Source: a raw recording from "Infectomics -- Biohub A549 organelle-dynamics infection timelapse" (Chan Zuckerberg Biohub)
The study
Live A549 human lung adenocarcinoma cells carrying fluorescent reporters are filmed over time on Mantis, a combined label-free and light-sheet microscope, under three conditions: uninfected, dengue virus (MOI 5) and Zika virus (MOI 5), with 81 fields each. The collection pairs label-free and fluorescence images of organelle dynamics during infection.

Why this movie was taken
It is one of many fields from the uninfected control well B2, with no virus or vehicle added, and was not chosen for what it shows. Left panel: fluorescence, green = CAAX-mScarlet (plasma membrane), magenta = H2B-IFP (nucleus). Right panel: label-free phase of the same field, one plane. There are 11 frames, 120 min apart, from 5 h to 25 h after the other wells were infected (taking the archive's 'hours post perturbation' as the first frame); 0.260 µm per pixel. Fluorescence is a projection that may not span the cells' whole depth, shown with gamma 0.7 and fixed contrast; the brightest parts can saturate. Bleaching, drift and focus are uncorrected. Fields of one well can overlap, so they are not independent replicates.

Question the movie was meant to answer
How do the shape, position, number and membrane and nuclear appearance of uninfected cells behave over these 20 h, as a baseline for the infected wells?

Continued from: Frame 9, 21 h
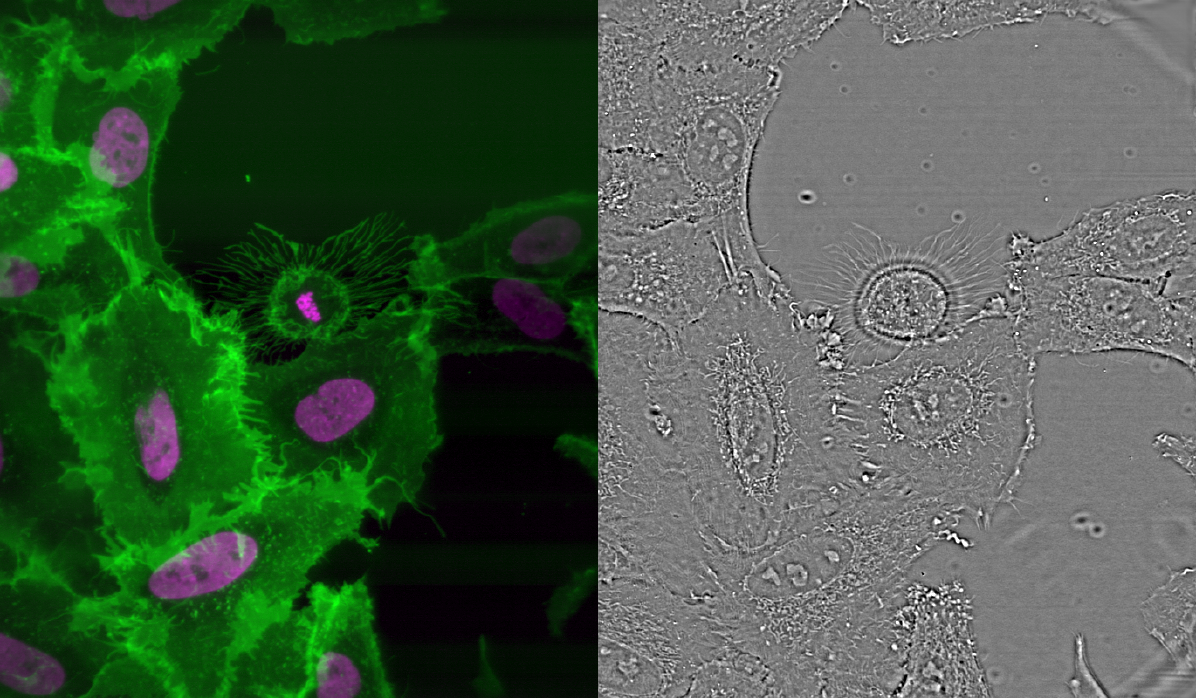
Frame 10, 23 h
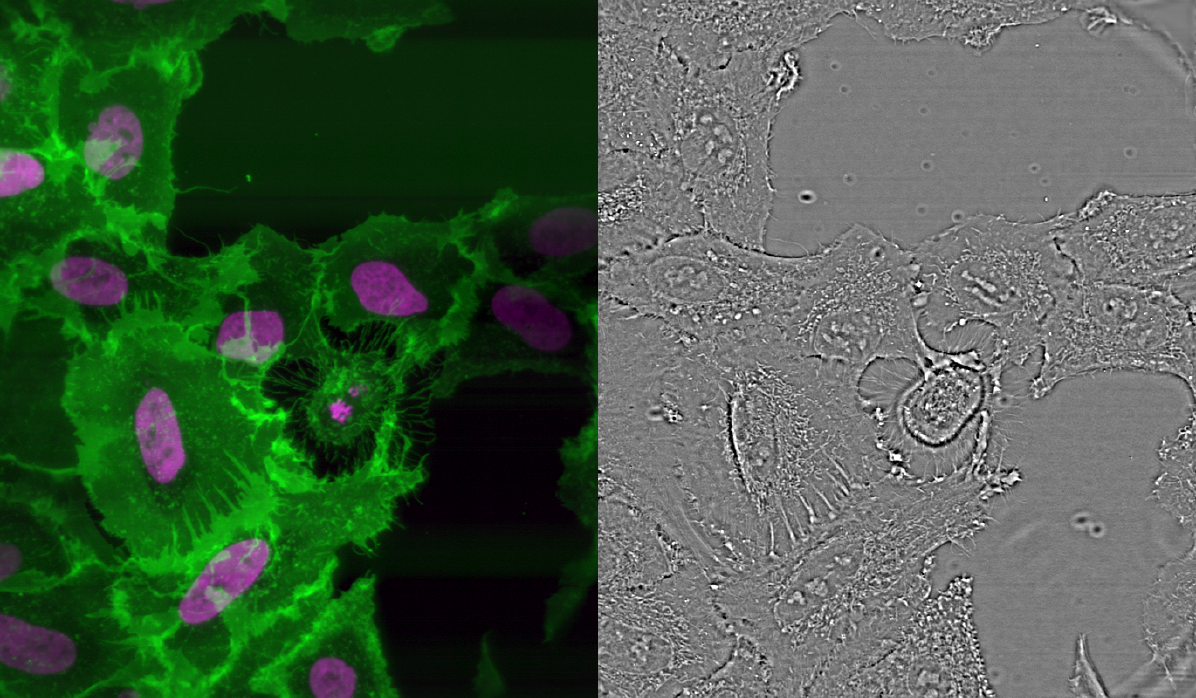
The uppermost cell has finished dividing, and the neighbour beneath it has entered mitosis. Two spread cells with nearly equal H2B totals, each about 60% of the mother's at 19 h, now occupy and extend beyond its fibre-lined footprint. Their nuclei are about 37 µm apart, roughly perpendicular to the former plate and, at 18–21 µm, each shorter than the mother's 29 µm nucleus, as daughters should be. Chromatin has decondensed and phase shows nuclear structures probably representing re-forming nucleoli. Retraction fibres may have guided respreading, as in other cells (PMC7614879). Metaphase to spread daughters took at most about 2 h, and the H2B split matches that of the upper-left pair at 17 h, so that earlier division is now well supported.

The lower neighbour has gone from an interphase nucleus to a compact H2B cluster about 5–6 µm across in a rounded body ringed by retraction fibres. A much smaller, fainter H2B clump about 6 µm away could be unaligned chromosomes; a tilted anaphase set partly outside the projected depth is possible, and apoptosis is less likely.

The large cell stays spread, with H2B now restored along its nucleus, further supporting tilt. A small, dim H2B body lies just off the nucleus's upper tip, where the micronucleus candidate was last seen at 17 h, so it probably persists.

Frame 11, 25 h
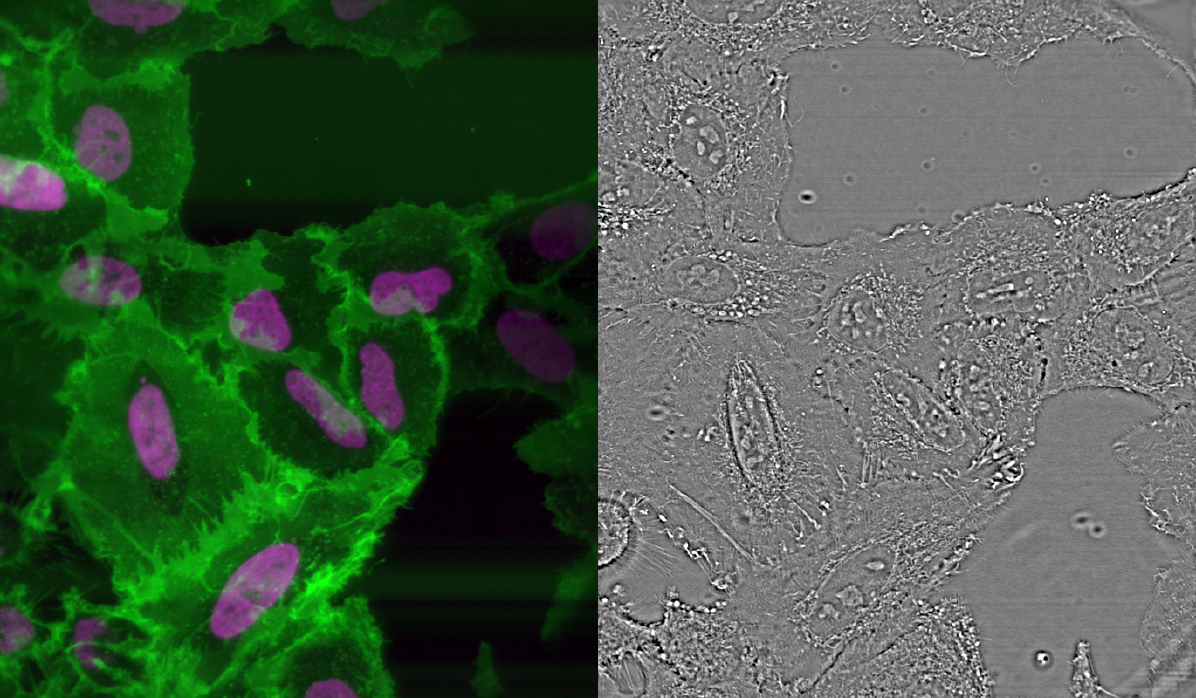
The lower neighbour has completed division, confirming mitosis rather than the apoptosis I had kept open at 23 h. Two cells with nearly equal H2B totals, each about two thirds of the mother's, fill its fibre-lined footprint, and their nuclei, about 15 µm apart, lie on either side of a new membrane border. Both nuclei are long and slender, probably squeezed as the daughters flatten between neighbours. Neither shows a micronucleus, so the fainter clump was probably incorporated. The earlier pair's right-hand nucleus has become lobed under overlapping membrane, probably also from deformation.

The small H2B body is now clearer off the upper tip of the large cell's nucleus, in the place of the dim spot at 23 h, supporting a persistent micronucleus in a still-healthy cell.

At the left margin, a newly rounded cell is ringed by retraction fibres in phase and CAAX-mScarlet, so it is probably mitotic, but its chromatin lies almost wholly out of view. Just below, two smaller nuclei about 19 µm apart, one crescent-shaped, replace one larger one, so another division is probable.

This field's uninfected baseline thus includes reversible protrusion, unstable contacts, mitotic rounding with respreading within hours, and no clear death.

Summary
These uninfected A549 cells form a loose sheet that remodels through reversible protrusion, contacts that open and reseal, and division. From 5 to 15 h, lamellae and ruffles advanced and withdrew by roughly 5–15 µm between frames, out of step between neighbours, while most matched nuclei moved less; branched actin and adhesion turnover probably drive this. The uppermost cell made, lost and remade contacts, and by 15 h overlapped the neighbour beneath. A pair of cells at upper left at 17 h are very probably daughters: each nucleus held a little over half of the single earlier nucleus's H2B, although no mitotic figure was caught. At 21 h the uppermost cell had rounded over retraction fibres with condensed chromosomes; by 23 h two spread cells occupied its footprint, their nuclei about 37 µm apart. The lower neighbour followed, mitotic at 23 h and two cells by 25 h. Division and cells arriving from outside turned the bare area between groups into smaller, smooth-edged gaps. A rounded, fibre-ringed cell at the left margin at 25 h is probably mitotic too. No cell was seen to die.

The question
The movie answers partly. Shape and position: cell edges change substantially within 2 h, without steady directed migration (5–15 h). Number: visible nuclei rise from about 10 to about 17, counting cropped ones; two divisions were filmed (21–25 h), a third is well supported by H2B halving (17 h), another is probable (25 h), and the rest is entry from outside. Membrane: CAAX-mScarlet keeps outlining ruffles, fingers and overlaps, without a field-wide change in pattern. Nuclei: most stay smooth ovals, but slender, lobed and partly masked forms occur (9, 15–19, 25 h), and a lobed one regained its oval shape by 21 h. Rounding and chromatin compaction therefore are not by themselves viral effects. One field with 2 h gaps cannot give rates. H2B signal fell sharply between 5 and 7 h here and in two other uninfected fields, probably from bleaching or illumination, and the projection misses part of tilted nuclei and rounded cells, so intensity comparisons need care.

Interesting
1. The large cell carries a small H2B body beside its nucleus from 5 to 17 h, moving from the lower to the upper nuclear tip, and again at 23–25 h, suggesting a tolerated micronucleus. HeLa micronuclei can last a whole cell cycle (PMC2851613). Confidence is moderate, because it was lost from view at 19–21 h. A neighbouring nucleus trailed an H2B strand from 15 to 19 h, possibly a chromatin bridge. Lamin B1 and cGAS staining, with z-stacks, would test both and their envelope integrity; cGAS activation could affect antiviral baselines.

2. Two touching neighbours entered mitosis within about 2 h of each other. They could be sisters with similar cycle timing, or respond to shared local conditions; their H2B totals differed about 1.4-fold beforehand, which weakens the sister idea. Chance is equally possible, so confidence is low. Lineage tracking from earlier frames with a FUCCI reporter, across many fields, would separate these.

3. After division, one daughter nucleus became lobed and the later pair were long and slender at 25 h. Crowding or overlapping lamellae may squeeze newly formed nuclei, and a non-dividing neighbour's nucleus, bilobed under overlapping membrane at 15–19 h and oval by 21 h, shows that such shapes can be reversible; an envelope-reassembly or segregation defect is the alternative. The shapes are clear, the cause uncertain. Faster 3D imaging with a lamin reporter, isolated versus crowded daughters, and mild actomyosin inhibition after mitosis would test this.

